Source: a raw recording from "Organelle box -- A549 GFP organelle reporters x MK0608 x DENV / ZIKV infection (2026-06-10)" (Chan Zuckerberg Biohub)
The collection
Live A549 human lung adenocarcinoma cells, each well with one GFP organelle marker and one mCherry virus reporter, are filmed with or without dengue or Zika virus, and with MK-0608 (an inhibitor of viral genome replication) or its solvent DMSO. The TOMM20 set pairs uninfected and Zika-infected wells, each with DMSO or 30 uM MK-0608.

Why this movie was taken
It is one field of the uninfected, DMSO (vehicle) control. Top left: GFP-TOMM20 (mitochondrial outer membrane). Top right: label-free phase, one plane. Bottom left: mCherry pAL17, a ZIKV translocation sensor; from general knowledge, such sensors are anchored in the endoplasmic reticulum and enter the nucleus once cut by the viral protease. Bottom right: merge, GFP green, mCherry magenta. Spinning-disk confocal, 0.352 µm per pixel. Only 4 frames, at 0, 6, 12 and 18 h after the first, so cells can move, divide or detach unseen. GFP is a maximum projection that may not span the whole cell depth. Fluorescence is reduced in size, gamma 0.7, fixed contrast; the brightest parts can saturate. Bleaching, drift and focus are uncorrected. Fields of one well may overlap and are not independent replicates.

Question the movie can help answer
Without virus or drug, what do the mitochondria, the sensor signal and the cells look like over 18 h, and does anything change?

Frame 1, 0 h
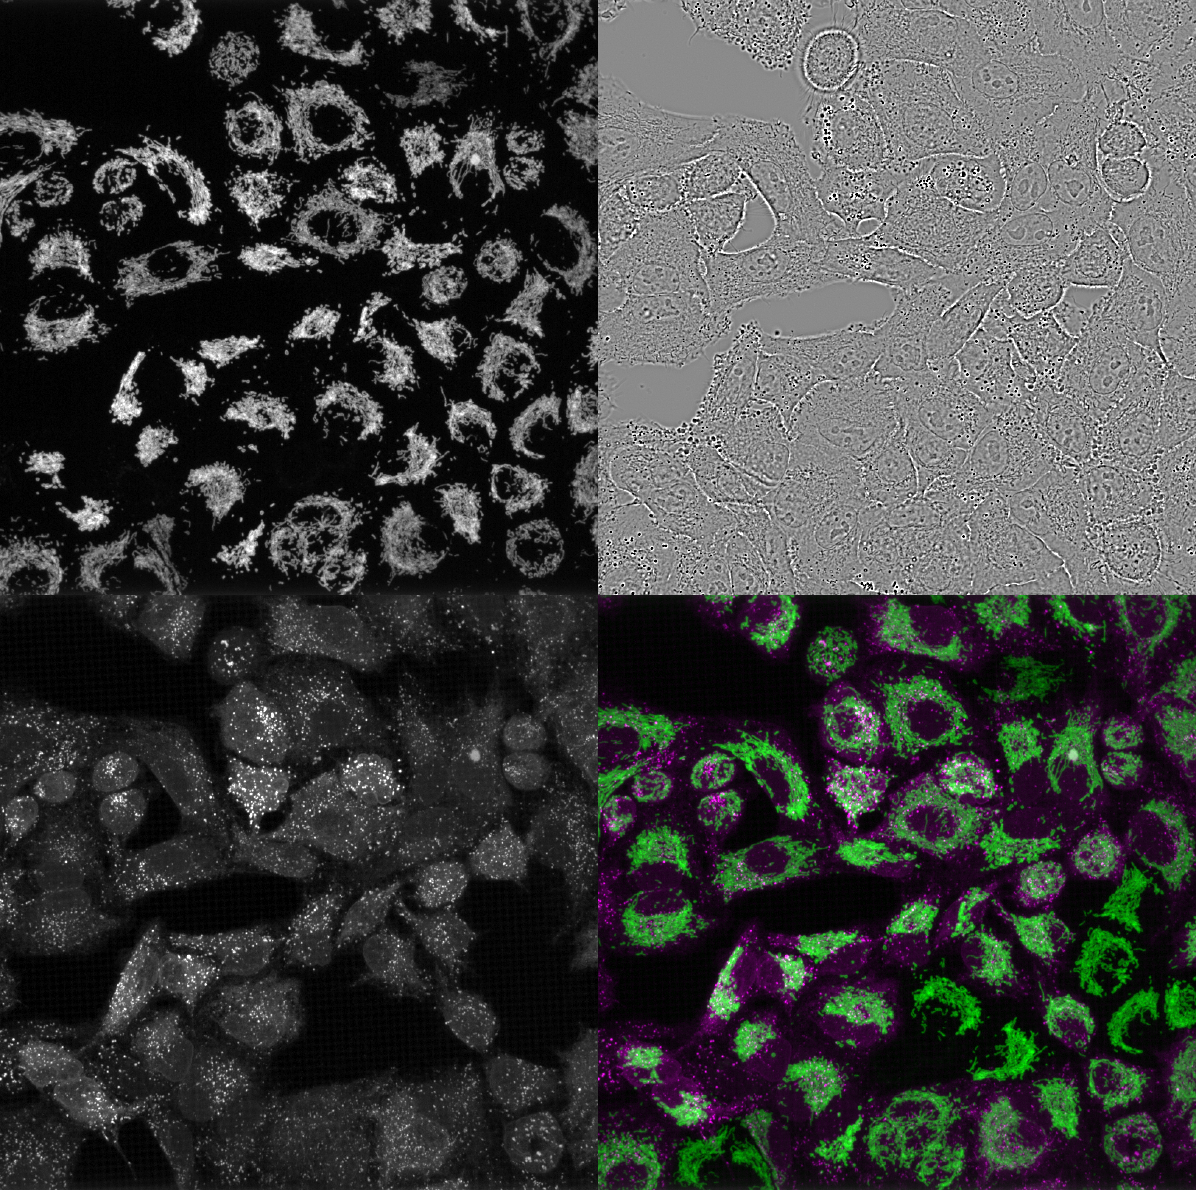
A549 cells are epithelial-like lung carcinoma cells that grow as an adherent sheet, and here they form a nearly confluent, healthy-looking layer with a few open gaps, about 6% of the field. TOMM20 is a receptor of the outer-membrane import complex, so its GFP tag outlines mitochondria, which normally fuse, divide and travel along microtubules. Most cells hold a dense network of short tubules and threads around the nucleus, often massed as a crescent on one side, with longer filaments in the well-spread cells.

The sensor should sit on the ER and release mCherry to the nucleus only when viral protease cuts it. With no virus, any nuclear signal would be background. It appears as a dim haze over cytoplasm and nucleus alike, plus many bright puncta, without obvious nuclear concentration. The puncta are not a typical ER pattern; they are probably lysosomal mCherry, which keeps fluorescing in lysosomes [PMC3931630], or aggregates. Sensor level varies widely, and some cells with clear mitochondria, including a group of about six at the right, show almost none, so not every cell could report infection.

The population is probably cycling. One rounded, phase-bright cell has mitochondria scattered throughout, as in mitosis. A second round cell near the lower right has no visible nucleus and a central band empty of mitochondria and mCherry, as if chromosomes filled it. Paired small round cells resemble new daughters.

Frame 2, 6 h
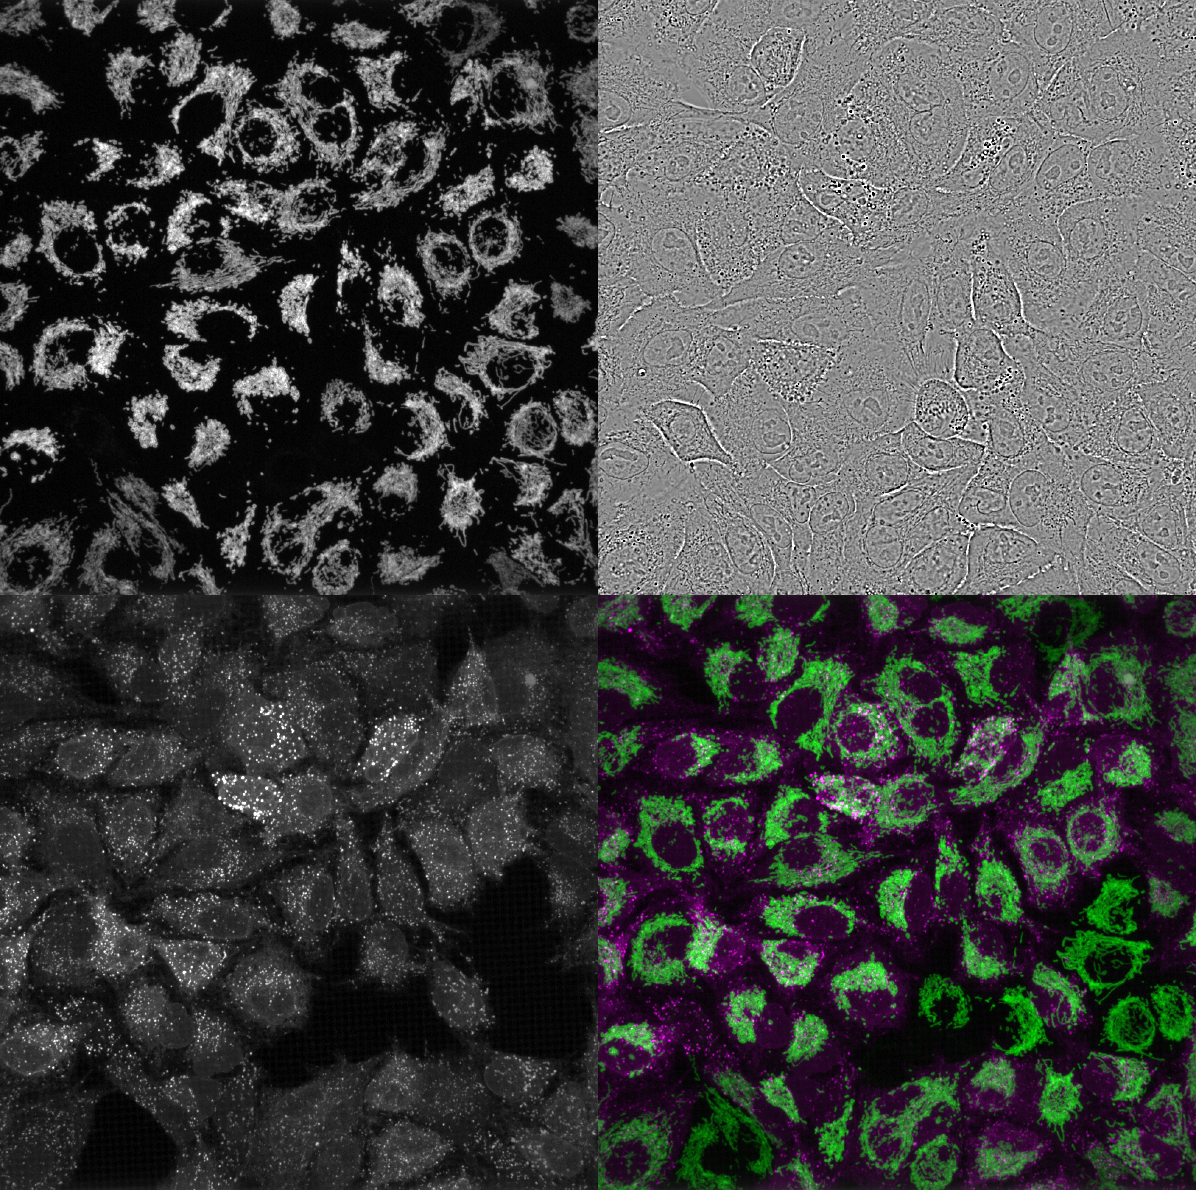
The A549 cells have almost closed their sheet: apart from a sliver near the upper left edge, the open gaps seen at 0 h are now covered by thin, flat cytoplasm with clear nuclei beneath. Spreading and migration, with some added cells, probably did this. The rounded cells and the small round pairs of 0 h can no longer be traced with certainty. One pair near the right side probably became two flattened neighbours with rings of mitochondria around their nuclei, as expected of daughters re-spreading after division, but six unseen hours prevent firm tracking.

Division continues inside the sensor-poor group at the right. One of its cells has rounded up, shows no nuclear outline, and keeps its mitochondria around a clear centre crossed by a bar-like row of structures in phase: very probably chromosomes gathering at a mitotic plate. It lacks sensor, so carrying the sensor is not needed to explain the rounding.

Mitochondria elsewhere remain perinuclear crescents and rings. In several cells they look shorter and more beaded, while others keep long filaments, so there is no uniform fragmentation; focus could contribute.

The sensor still forms puncta, very bright in a few cells. In many cells the dim haze also fills the nucleus at about the level of the cytoplasm, as at 0 h, so without viral protease nuclear mCherry is low but not absent. That is the background an infected well must exceed.

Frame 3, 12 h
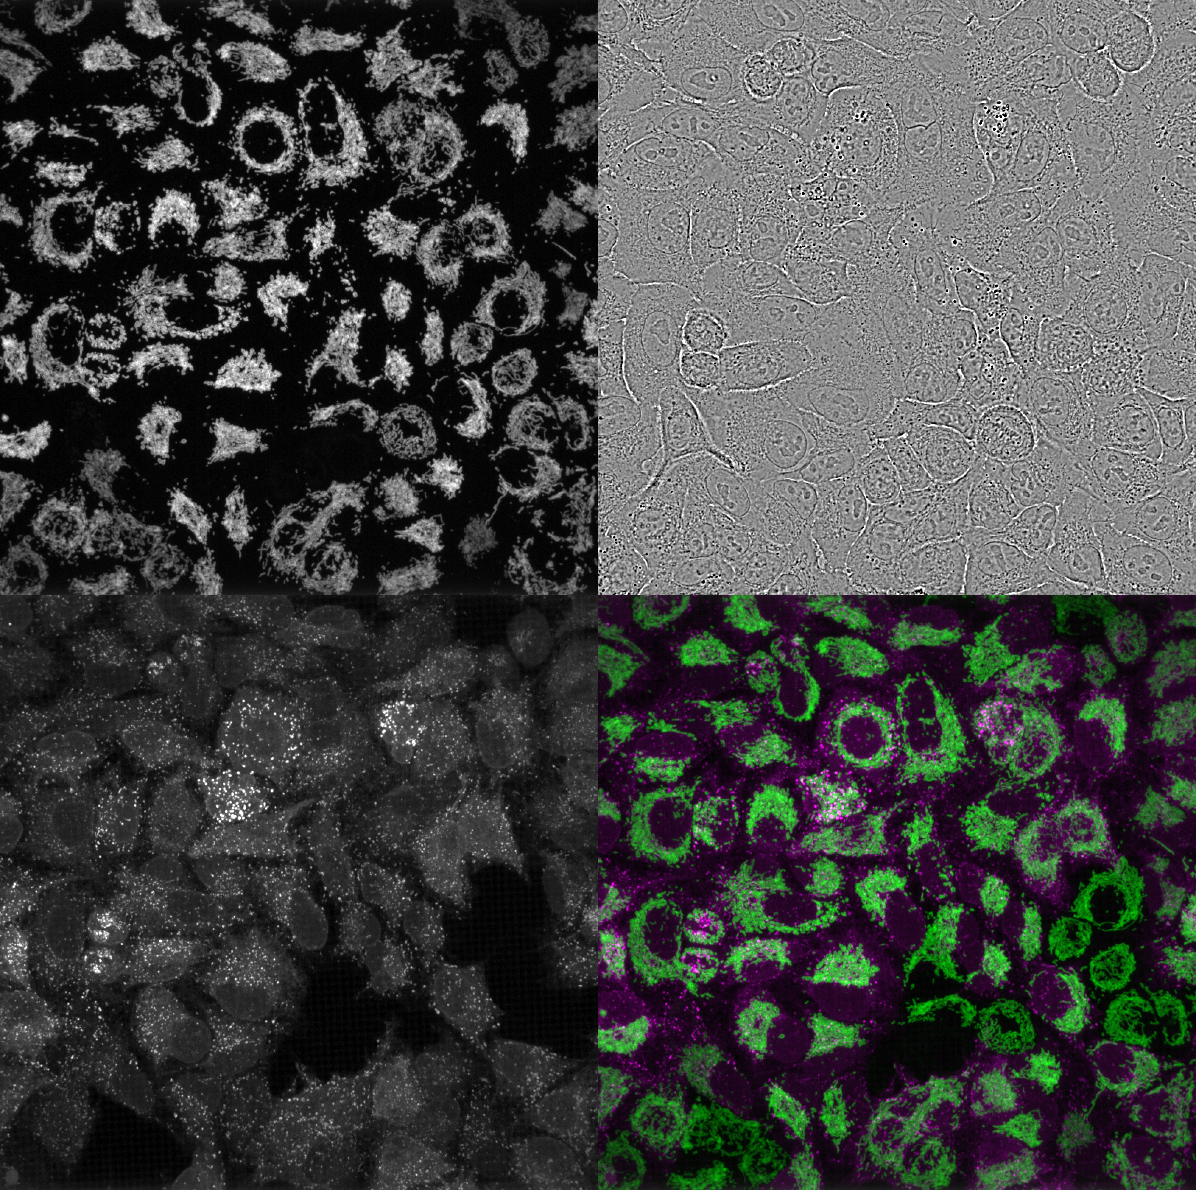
The untreated A549 sheet keeps proliferating even though it is confluent. A rounded cell in the sensor-poor group at the right has lost its nuclear outline and holds short mitochondria around a narrow clear band, as expected of a cell at the mitotic plate; mitochondria fragment in mitosis so that both daughters can inherit them [PMC8595210]. New pairs of small, rounded neighbours also sit in the layer, at the upper edge and, clearest, beside a large ring-shaped cell on the left, where a sensor-bright cell lay at 6 h. These are probably recent daughters. Both cells of the left pair hold mitochondria and bright sensor puncta, as expected if long-lived vesicles or aggregates are shared out at division. In the sensor-poor group, two compact round cells now occupy the area where one larger cell lay, hinting that lack of sensor is inherited too.

The most puncta-rich cells also carry many phase-dark granules, which fits a lysosomal or other vesicular store but does not prove it. Granules lie around the sensor-poor compact cells as well, so they probably do not depend on the sensor.

Mitochondria in many central and left cells now look like short rods and beads, while cells at the right keep long threads. The shift is slight, and crowding, light exposure or focus could explain it; virus cannot. A few nuclei stand out slightly in the mCherry haze, but none is strongly filled.

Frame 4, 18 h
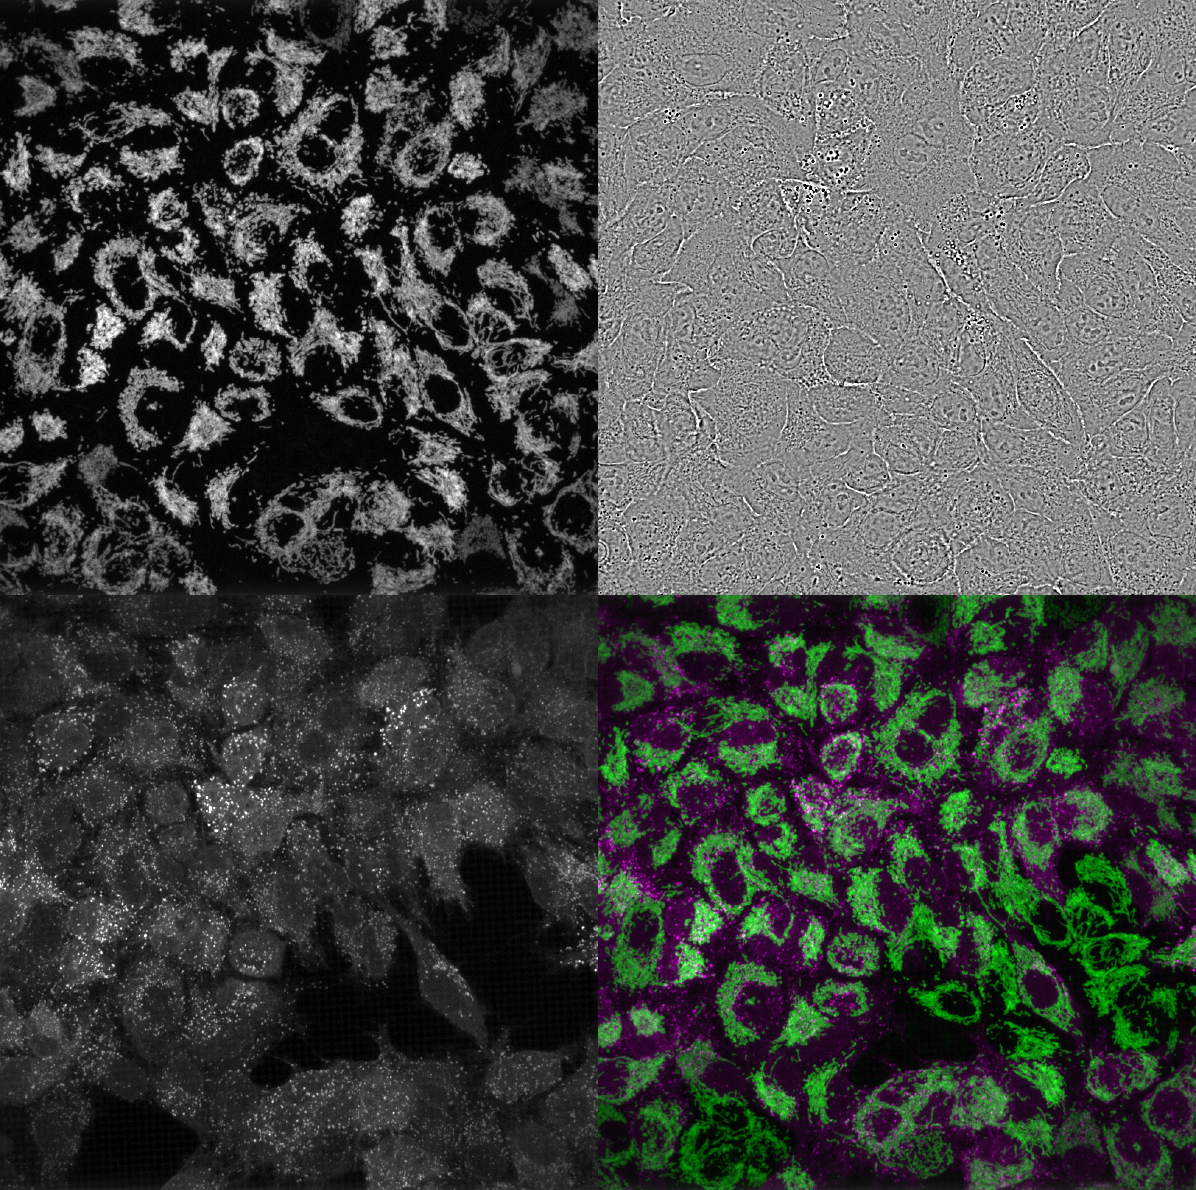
The sheet remodels by re-spreading and migration, with no sign of decline. The small rounded pair beside the large ring-shaped cell on the left is gone. Two flatter neighbours there now hold dense mitochondrial clumps amid sensor puncta, probably the same daughters after re-spreading. Compact round cells at the right have likewise given way to flatter cells with long mitochondrial threads. No cell shows a clear mitotic plate now, though one rounded cell near the lower edge has short mitochondria scattered throughout and no clear nucleus, so it may be in early mitosis.

A sensor-positive cell still bridges the sensor-poor patch, as one has in every frame. It is now drawn out from a compact, roughly 35 µm body into a spindle nearly 60 µm long, if it is the same cell, so cells still change shape when confluent. The patch persists and holds roughly ten cells with mitochondria against about six at 0 h. With the mitotic cells seen inside it earlier, this fits a related, non-expressing lineage growing by its own divisions with limited mixing, although unseen entry of cells is possible.

Short rods and beads persist centrally, with no spread to the threaded cells. The richest puncta still accompany phase-dark granules, supporting a long-lived vesicular store. Nuclei, including the spindle cell's, show only dim mCherry haze: across 18 h, division and crowding alone produced no strong nuclear translocation here.

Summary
Uninfected A549 cells kept spreading, rearranging and dividing in vehicle alone. At 0 h the sheet had open gaps over about 6% of the field; by 6 h thin cytoplasm had closed nearly all of them. Rounded, very probably mitotic cells appear at 0, 6 and 12 h, the last two within a sensor-poor group at the right, and a possible one at 18 h. Pairs of small round cells at 0 and 12 h were probably new daughters, and flatter cells occupied those places at the next frame. At 18 h the sheet was intact, and the sensor-positive cell bridging the sensor-poor patch, present in every frame, had become a long spindle.

Mitochondria remained perinuclear crescents and rings outside mitotic cells. Left and central cells look slightly more beaded from 6 h, clearest at 12 and 18 h, while others kept long threads; no clear field-wide change was measurable. This may reflect the balance of fusion and fission, crowding, light exposure or focus.

The sensor should stay on the ER unless viral protease cuts it. Its mCherry formed a dim haze plus puncta, probably lysosomes or aggregates, without strong nuclear filling. Expression varied widely, and sensor-poor patches persisted.

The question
The movie answers this partly. All four frames show an attached sheet, mostly perinuclear mitochondria and no strongly mCherry-filled nucleus, so confluence and division did not imitate translocation here. Weak nuclear haze, typically about 0.8 to 1.0 times the cytoplasmic level, is present in all four frames and is the background that infection must exceed. In an infected vehicle field of the same set, the clearest filled nuclei at 18 h are about 2 to 7 times brighter than their cytoplasm, so the same sensor can show the difference. Things do change: gaps close between 0 and 6 h, cells rearrange and divide, and mitochondria look shorter in some cells. Zika fragments mitochondria in neural stem and glioblastoma cells [PMC7785723], but mild shortening alone would be weak evidence of infection here. One field, four time points and uncertain tracking give no division rate, cannot exclude brief events or rare deaths, and cannot separate vehicle effects from normal culture, since no solvent-free well is shown.

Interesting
1. The sensor-poor patch at the right holds about six cells with mitochondria at 0 h and roughly ten at 18 h, with mitotic cells inside it at 6 and 12 h. Non-expressors therefore seem to breed true as a related clone; the mitoses are fairly sure, the lineage is not. Their long mitochondrial threads at 18 h might suggest that sensor load shortens mitochondria, but detached mitochondria were not clearly longer in sensor-poor areas at earlier times or in other uninfected fields. Film every 10 minutes to trace lineages, and compare sorted non-expressors with sensor-free parental cells.

2. A few neighbouring cells in the upper middle hold very bright puncta and phase-dark granules in every frame, suggesting a lasting vesicular store. Granules also lie around sensor-poor cells at 12 h, so sensor probably enters vesicles that exist without it. The association is fairly sure, its identity is not. Co-stain for LAMP1, lipid and ER, and test lysosomal inhibition.

3. At 0 h one upper-right cell has a smooth, round body about 3.5 µm wide, bright in both GFP and mCherry, with mitochondria radiating around it; similar, dimmer bodies appear nearby at 6 and 18 h, though none was found at 12 h. It could be an aggresome at the centrosome, or autofluorescent material that bleaches. Confidence is low. Check unlabelled cells and a third spectral channel, and stain γ-tubulin, vimentin and ubiquitin.

